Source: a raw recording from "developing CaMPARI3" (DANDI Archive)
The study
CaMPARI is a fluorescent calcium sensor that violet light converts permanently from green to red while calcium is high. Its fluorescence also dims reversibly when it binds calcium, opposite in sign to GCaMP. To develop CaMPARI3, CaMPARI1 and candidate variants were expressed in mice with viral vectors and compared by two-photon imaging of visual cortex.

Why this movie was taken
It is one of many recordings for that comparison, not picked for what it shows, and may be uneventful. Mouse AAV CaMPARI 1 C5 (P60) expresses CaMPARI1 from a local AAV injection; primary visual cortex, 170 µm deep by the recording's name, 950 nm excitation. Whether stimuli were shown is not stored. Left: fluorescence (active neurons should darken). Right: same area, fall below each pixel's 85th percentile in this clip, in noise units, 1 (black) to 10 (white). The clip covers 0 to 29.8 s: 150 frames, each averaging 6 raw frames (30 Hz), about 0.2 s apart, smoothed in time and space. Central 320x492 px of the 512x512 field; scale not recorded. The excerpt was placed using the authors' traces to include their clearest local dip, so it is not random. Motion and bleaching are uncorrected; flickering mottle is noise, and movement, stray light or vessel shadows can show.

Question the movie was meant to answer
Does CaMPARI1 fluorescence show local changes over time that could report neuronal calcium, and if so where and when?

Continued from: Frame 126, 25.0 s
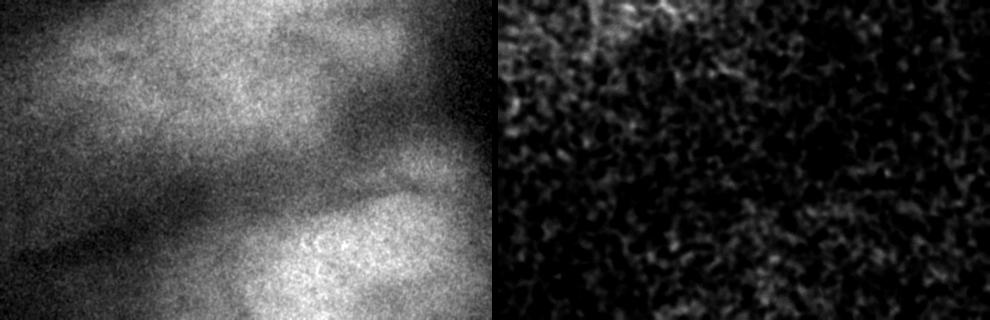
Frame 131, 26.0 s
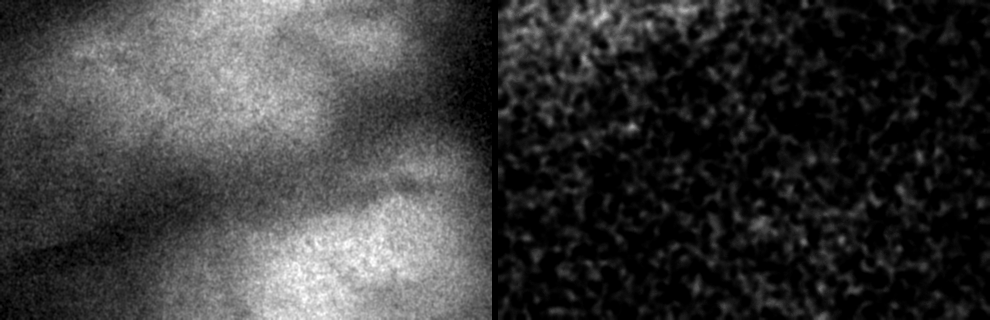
The two most cell-like candidates dim again in their original places. In the lower area, the compact spot below the cleft is about 7% below its surroundings from 25.2 to 25.6 s and half recovered by 26.0 s. It coincides with the second candidate of 11 to 13 s and with the same bright, cell-like structure. In the upper area, a small spot near the inner margin strengthens through 25.4 s and holds to 26.0 s, almost 8% down. It is the third candidate's place, not a new one. Recurrence on the same structures is what two neurons firing in separate bouts would produce, with calcium-bound CaMPARI1 dimming each one.

The upper edge and outer corner stay dim, and the field is at a broad low, about 5% down, so both repeats again fall within a shared dimming. A depth change acting on small bright structures could therefore mimic them. The tissue has shifted slightly sideways, but correcting that leaves both dips in place. The short element near the outer margin fades, and elsewhere in the lower neuropil deficits thin.

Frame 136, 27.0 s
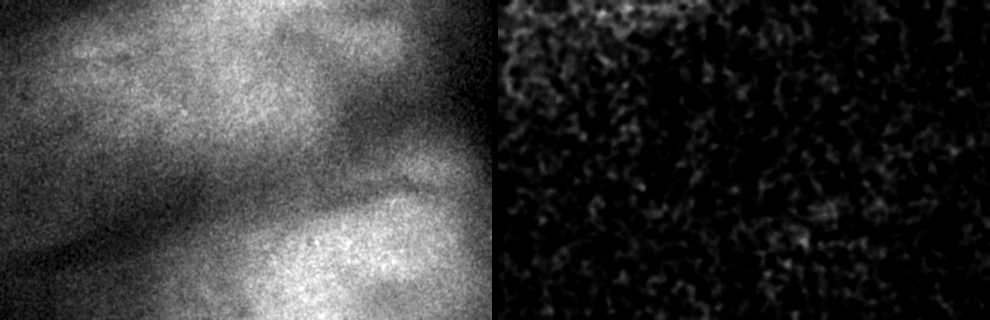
The small spot near the inner margin of the upper area recovers as the tissue around it brightens. Its deficit falls from almost 8% below its surroundings at 26.0 s to about 5% at 26.4 s and 3% at 26.8 s, and in the fall map it has split into faint grains by 26.6 s. Counting the weaker dimming from about 24 s, the episode lasts nearly 3 s. Calcium leaving CaMPARI1 in one cell or knot of processes would suit this gradual return, though the smoothing and the shared recovery also slow it.

The upper area's outer corner also recovers gradually, leaving the strongest deficit as a thin strip along the cut edge. The field rises from about 5% to 3% below its level at 9.8 s, and the sideways displacement relaxes with it, so one event probably links the motion and the light. A vessel narrowing again would let both return. In the lower neuropil, the second candidate's spot is mostly recovered. Another near the cut edge at 26.4 to 26.6 s fades quickly, and one below the cleft, present from 26.8 s, is too new to judge.

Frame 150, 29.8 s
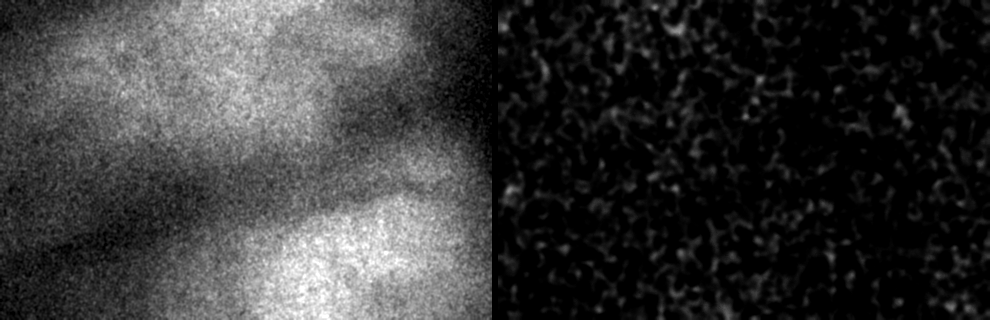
The whole cortical field recovers to about its level at 9.8 s, then dims again in its upper part, with no local calcium event that stands apart. The strip along the upper edge thins by 27.4 s and is gone by 28.0 s, and the new spot below the cleft scatters and fades over the same second. Brightness peaks at about 28.2 to 28.4 s, some 3% below the peak near 19.8 s. So shared a recovery suits a change in blood volume or light better than calcium clearing from particular cells, and reversibility again argues against bleaching.

The upper area then loses about 3% by 29.8 s and its edge more, while the lower area hardly changes; the mottle everywhere is partly the noisier final frame. A short curved element in the outer part of the upper area strengthens from 29.4 s, too late to judge.

Over the clip, the best candidate for neuronal calcium is the cell-sized spot in the lower area, dim at about 11.2 to 13.2 s and again near 25.4 s. It is unconfirmed, because both dips fall within field-wide dimming.

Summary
Neurons in visual cortex express CaMPARI1 after AAV infection. When they fire, calcium binds the sensor and its green fluorescence dims; as calcium is cleared, it should recover, slowed by the sensor's slow calcium release (PMC6202339). Single frames show two diffuse areas separated by a dark band, probably a vessel shadow. Averaging the clip reveals ring-shaped cell bodies with dark centres, probably nuclei, in both.

The main event is shared. From about 10.2 s the whole field dims, about 8% below its 9.8 s level at 14.4 s, with the lower area leading by 0.2 to 0.4 s. It recovers and overshoots by 2.6% near 19.8 s, falls again by about 5% near 25.5 s, and recovers by 28.4 s. The upper edge swings most, by 13% and 11%. Within this, a cell-sized spot in the lower area dims from about 11.2 to 13.2 s and again at 25.4 s. A neurite-like streak nearby is dimmest at 14.0 s and gone by about 16.4 s.

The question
Only partly answered. CaMPARI1 fluorescence does show reversible falls, but most are field-wide. The best local candidate is the lower spot: about 7% below its surroundings at 11.6 to 12.8 s, recovering while the field still darkens, and returning to the same cell-like structure at 25.4 s. A second cell-like patch, at the inner margin of the upper area, dips near 4, 13, 15 and 26 s. CaMPARI1 neurons in mouse visual cortex typically dim by about 10% during gratings (PMC9871923), so these sizes are plausible. But across the field, isolated brightenings are as common and as strong as dimmings, and both of the spot's dips fall within shared dimming. Sideways motion is under a tenth of a cell-body width and does not explain them; a change in depth is not excluded. I cannot tell whether the spot is the authors' dip.

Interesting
First, brightness peaks near 9.7, 19.8 and 28.4 s, 9 to 10 s apart, and the tissue shifts slightly in step. Slow vessel oscillations at 0.05 to 0.25 Hz occur in mouse cortex (PMC12361817), and vessel dilation dims even calcium-insensitive GFP (PMC12119086). In another recording from this animal, the strongest dimming follows a broad vessel shadow. My confidence in a vascular cause is moderate; a calcium-insensitive red fluorophore and a vessel dye would test it.

Second, the lower spot dims and recovers on its own course, while the field is darkest 2 s later. A neuron active early in a wider bout, followed by vessel dilation, could do this. My confidence is low to moderate. A co-expressed red calcium sensor with volumetric imaging, with and without tetrodotoxin, would separate calcium from light and depth.

Third, small dark gaps in the expressing tissue keep their place throughout. They could be capillaries or unlabelled cell bodies. That they are structural is likely; their identity is a guess. A z-stack with intravascular dextran and a nuclear stain would identify them.

